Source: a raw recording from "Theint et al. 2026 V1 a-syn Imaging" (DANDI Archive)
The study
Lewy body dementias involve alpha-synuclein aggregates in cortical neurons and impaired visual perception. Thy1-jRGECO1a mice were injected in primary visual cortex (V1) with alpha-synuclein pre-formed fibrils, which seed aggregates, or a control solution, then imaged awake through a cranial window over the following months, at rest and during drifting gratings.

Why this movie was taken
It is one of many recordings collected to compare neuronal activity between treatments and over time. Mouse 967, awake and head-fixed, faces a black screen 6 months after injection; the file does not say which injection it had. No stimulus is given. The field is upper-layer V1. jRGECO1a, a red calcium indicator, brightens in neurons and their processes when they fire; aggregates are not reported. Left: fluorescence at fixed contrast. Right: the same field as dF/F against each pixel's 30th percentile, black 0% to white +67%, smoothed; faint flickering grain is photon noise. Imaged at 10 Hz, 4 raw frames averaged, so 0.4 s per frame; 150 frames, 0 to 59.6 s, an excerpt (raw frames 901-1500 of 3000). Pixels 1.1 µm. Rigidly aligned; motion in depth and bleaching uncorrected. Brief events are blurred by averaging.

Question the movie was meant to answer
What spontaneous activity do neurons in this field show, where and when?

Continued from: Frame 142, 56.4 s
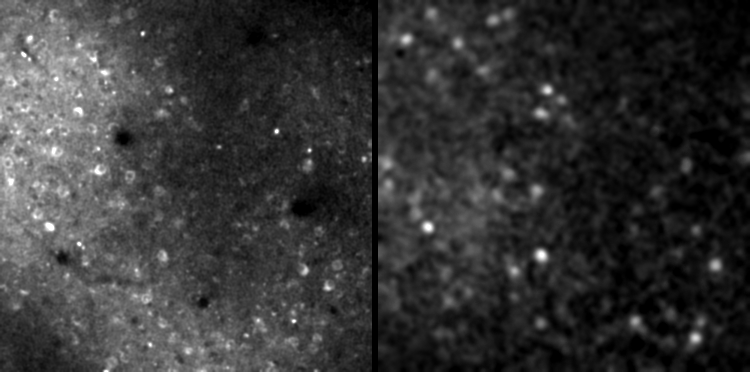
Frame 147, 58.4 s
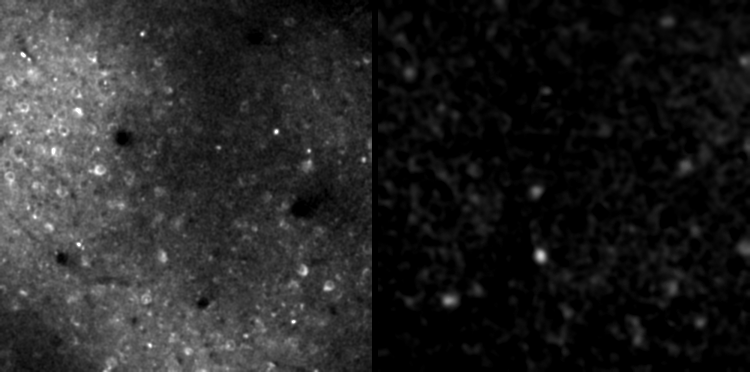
The joint activity of 56.4 s narrows over two seconds to one dominant neuron, with most cells fading on their own schedules. The lead neuron climbs further, peaks around 57.2–57.6 s with its body glowing in fluorescence, and is still raised but clearly dimmer now. A rise and graded fall this long repeat its behaviour around 40 s and suggest sustained spiking that loads the cell with calcium, then slackens. The neuron above it peaks at 56.8–57.2 s and declines slowly, so it too probably keeps firing at a lower rate.

Two neighbours at the dense tissue's upper inner margin stay bright at 56.8 s and fade stepwise until about 58.0 s. That is slower than jRGECO1a decay alone, which points to continued spikes, and it supports real firing in the joint rise of 56.4 s. The compact source above the lower dense-tissue vessel weakens by 57.2 s and brightens again at 57.6 s, favouring renewed firing.

Now the neuropil has fallen slightly below its usual level and most cells are quiet. The rings are nearly as sharp as usual, so the shared activity itself has probably ended. A lower dense-tissue cell, raised on and off since 56.0 s, is bright again, consistent with repeated weak firing.

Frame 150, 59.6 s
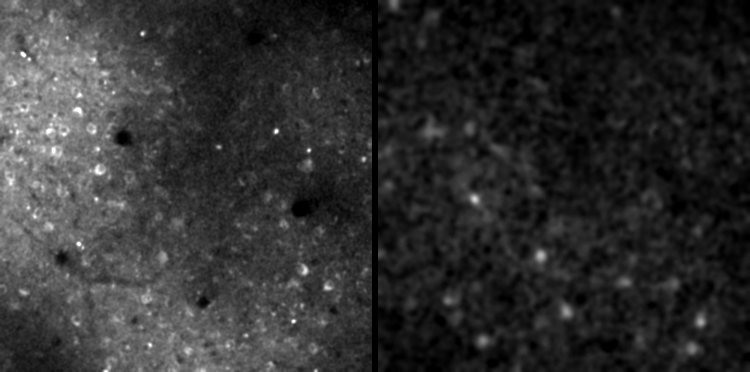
Firing ends the excerpt as it began, in a few scattered neurons, after a short lull. At 58.8 s the lead neuron, the one above it and the lower dense-tissue cell all fall together. The lead cell keeps about a third of its 58.4 s signal and the others about half, which jRGECO1a can do in 0.4 s once spiking stops. The rings are as sharp as usual and the neuropil barely changes, so a shared pause in firing is likelier than a depth shift. The lower dense-tissue cell returns only weakly.

Now the lead neuron is moderately raised again, consistent with further spikes, whereas the one above continues to decay. Neurons near the lower vessel and in the lower corner also rise modestly as the neuropil recovers. A compact dense-tissue source is bright too; it flashed at 42.4, 43.6, 56.0 and 57.6 s, so it is probably a small cell body or process that fires repeatedly.

Across the minute, somatic activity was mostly sparse and staggered, yet it tended to rise when the neuropil rose, and the neuropil swung together over the whole field, including sharp dips without loss of focus. That argues for some shared, population-level input under the sparse firing, although movement limits how precisely joint firing can be timed.

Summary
Upper-layer V1 neurons, probably mainly layer 2/3 pyramidal cells, fire without visual drive in small, changing sets. Spikes admit calcium, jRGECO1a brightens in the soma, and the signal usually more than halves within one 0.4 s frame, as expected from its half-decay of about 0.11–0.18 s in V1 of Thy1 mice under anaesthesia (PMC6181368). At 0.0 s only a few cells are raised. Brief transients then pass between neurons. A sparse-flank cell fires at 1.2, 4.4, 6.0 and 8.4 s, and a cell beside the vessel at 19.6, 20.8, 23.2–24.4 and 27.2 s.

Firing clusters at 17.6–20.8 s, at 40.0–40.8 s and at 56.4–57.6 s. One neuron leads the last two: it is raised from 38.4 to about 43.6 s and again from 55.6 to 58.4 s, peaking near 39.6–40.0 and 57.2–57.6 s. Scattered firing remains at 59.6 s. The neuropil swings across the whole field by about 12% either way, with single-frame dips such as 6.0, 12.8, 25.2, 30.8, 37.2 and 47.2 s. In those dips rings stay sharp and the bright puncta barely change, so shared neuropil calcium probably fell; depth motion or a change in detection does not explain them.

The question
The movie answers this largely. Individual neurons across both flanks and mid-field show sparse, staggered and often repeated transients, most lasting one or two frames. The safest are those that rise or decay against the neuropil: several at 18.0–18.8 s, the vessel-side cell at 23.2–24.4 s, the sparse-flank cell at 33.2–34.4 s, and the lead neuron's two bouts. Under them runs a field-wide neuropil fluctuation, and more somata are active when it is high than chance alignment would give. At 40.0 s about twelve cells are active at once, more than independent firing would usually produce. This is evidence for loosely shared drive, not precise synchrony. Real movement blurs 18.4, 19.6 and 55.2 s, and small depth changes appear at 20.8 and 40.8 s, so weak cells there are uncertain. Spike counts and exact timing stay unknown, dark frames do not prove that cells are silent, and nothing here shows an effect of the unknown injection; similar neuropil swings appear in another recording of this mouse.

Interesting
1. One neuron is raised for several seconds twice, each time with the neuron above it joining. Decay is too fast to explain this, so sustained spiking is likely; greater excitability or slow calcium clearance in this cell are alternatives. I am confident of the long signals, not of the cause. Targeted electrical recording would separate them.

2. Neuropil calcium swings together across the field, in step with the number of active somata. It may carry long-range or recurrent input shared by many cells, as coherent neuropil in V1 is thought to (PMC5519560). I am fairly confident of the swings, less of their source. Local field potential, pupil and locomotion recordings would test this.

3. Neighbours at the dense tissue's inner margin brighten in turn (14.4–16.8 s) or together (56.4–58.0 s). Shared local input or coincidence could explain this; confidence is low. Neuropil-subtracted correlations against distance and shuffled event times would test it.

4. Small bright puncta persist throughout, largely without transients. They are probably indicator in lysosomes, known for jRGECO1a (PMC4846379), but could be lipofuscin. LAMP1 and phosphorylated-synuclein staining of the same tissue would distinguish these and test any link to aggregates.

